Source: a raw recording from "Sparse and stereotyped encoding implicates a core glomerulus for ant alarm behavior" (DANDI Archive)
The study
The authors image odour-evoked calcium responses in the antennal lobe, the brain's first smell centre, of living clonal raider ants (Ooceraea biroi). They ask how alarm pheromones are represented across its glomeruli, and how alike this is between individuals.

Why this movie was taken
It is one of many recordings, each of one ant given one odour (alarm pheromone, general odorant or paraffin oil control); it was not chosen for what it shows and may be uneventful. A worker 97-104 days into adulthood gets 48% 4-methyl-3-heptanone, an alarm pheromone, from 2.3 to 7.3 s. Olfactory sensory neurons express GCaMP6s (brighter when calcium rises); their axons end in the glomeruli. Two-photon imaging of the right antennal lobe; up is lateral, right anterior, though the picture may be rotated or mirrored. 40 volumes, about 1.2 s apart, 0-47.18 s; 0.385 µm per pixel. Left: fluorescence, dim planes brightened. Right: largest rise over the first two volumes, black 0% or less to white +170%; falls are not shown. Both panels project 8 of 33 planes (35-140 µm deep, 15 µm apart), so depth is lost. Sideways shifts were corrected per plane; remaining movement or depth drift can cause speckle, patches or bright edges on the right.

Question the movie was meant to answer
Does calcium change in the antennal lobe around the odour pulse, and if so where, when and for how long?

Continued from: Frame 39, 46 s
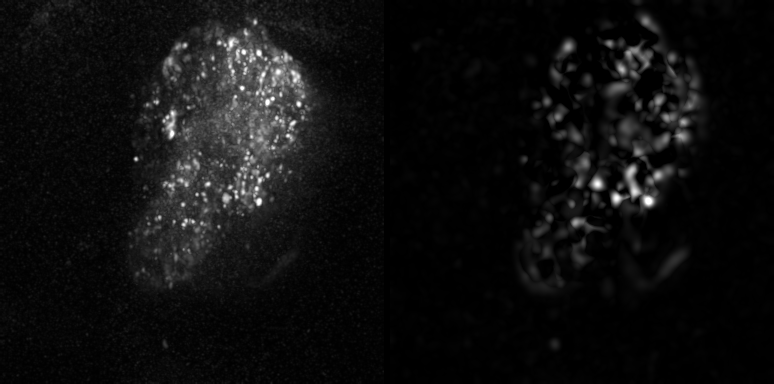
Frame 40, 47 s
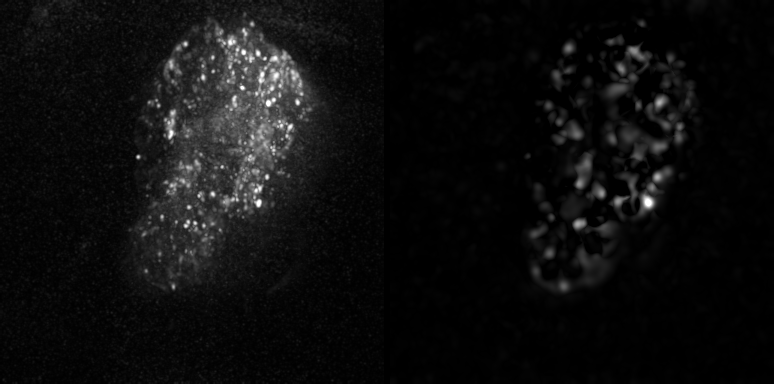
The lobe shifts again in the last volume, almost 40 s after the pheromone ended, so sensory calcium has no clear new rise to explain. The tip crescent returns around a punctum at the lobe's end, with a diffuse patch beside it, while the band outside the lobe nearly vanishes. Some patches in the main mass dim as others strengthen, which fits tissue moving through the imaged planes.

At the candidate input site, the bright oblique ridge thins within one volume into a weak strand, and a rim appears around a dark centre beside the unchanged lower spot. Calcium clearance could dim the ridge, but would not create the rim; a displaced glomerular outline could. The rounded glow remains, slightly dimmer and still unexplained.

Overall, the soft signal inside the clump rose to a little over a doubling at 7-10 s, fell below half by about 25 s and is close to zero now, and the upper spot and the pair in the main mass followed a similar course. A local sensory response lasting some tens of seconds is therefore likely. The lower spot, where the rise first appeared at 4 s, never faded and is probably displaced tissue. Recurring movement still blurs the size and duration, and lobe-wide recruitment is unsupported.

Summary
Olfactory sensory neurons carry odour information from the antenna to the antennal lobe, where calcium entry at their terminals drives transmitter release. GCaMP6s reports this input, not the lobe's output. At 0 s the axons show resting fluorescence in puncta and ring-like clumps, probably glomeruli. During the pheromone pulse a soft rise fills a clump about 10 µm across at one edge of the main mass. It is near 40% at 5 s, a little over 100% from 7 to 10 s, 70-105% until about 21 s, below half its peak by 25 s, and close to zero in the last volumes. A pair of small patches nearly 20 µm away and a patch on the opposite margin follow a similar course, as expected if a few sensory inputs rose together and calcium cleared slowly.

The tissue also moves. Around 5 s puncta rearrange and the central ring-like clump is largely lost; the lobe never returns fully to its starting arrangement. Later, edge rises and a band outside the lobe flare and vanish between volumes, notably at 21, 25, 31, 35, 39 and 44 s. Moving tissue explains these better than firing. The compact spot that appears at 4 s stays bright to the end, so it is probably a lasting offset too.

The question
The movie answers this in part. Calcium probably rises in sensory terminals of one glomerulus-sized site at the edge of the main mass, and perhaps in two or three smaller sites, from about 5 s. It peaks near the end of the pulse and fades over roughly 20-30 s. Three things support this. The rise grows from 5 to 8 s while puncta elsewhere keep their places. The rest of the lobe shows no such decay. And in this ant's other trial of the same odour, a similar trio, one larger site and a nearby pair, rises and fades slowly; responses at least as slow appear in two other ants. The time course is absent in the ant's one available recording with a different alarm compound. Few active sites also fits published work in which only a small fraction of glomeruli responded to alarm pheromones [PMC11265976]. The onset within the pulse, the 7 s peak and the 15 s glow are blurred by displacement, and slow depth drift or bleaching could speed the apparent decay. A neighbouring clump flares at 5 s and is back to its starting fluorescence by 12 s, but its flare coincides with the shift. Lobe-wide recruitment is unsupported. No paraffin oil control was available, so odour dependence is likely rather than proven.

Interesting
1. The response seems to outlast a 5 s pulse by some 20 s or more. Odour lingering around the antenna, continued receptor activation, or slow calcium clearance from terminals could do this; I am fairly confident of the slow decay, not of its cause. Measuring odour concentration at the antenna and recording spikes from the same neurons would separate them.

2. The lobe repeatedly enters a similar displaced position, often 4-6 s apart. Muscle contraction or haemolymph pumping could drive this. I am fairly confident of the movement but not its cause or regularity. Faster imaging with simultaneous video of the antennae, mouthparts and abdomen could test it.

3. The lobe moves to a lasting new position near 5 s, during the pulse. This could be a motor reaction to the alarm pheromone, which makes free ants unsettled and move away [PMC9941220], a response to the air pulse, or coincidence. I am fairly sure of the shift, unsure of any link. Repeated pheromone and paraffin oil trials, with a calcium-insensitive marker to track tissue, would separate these.

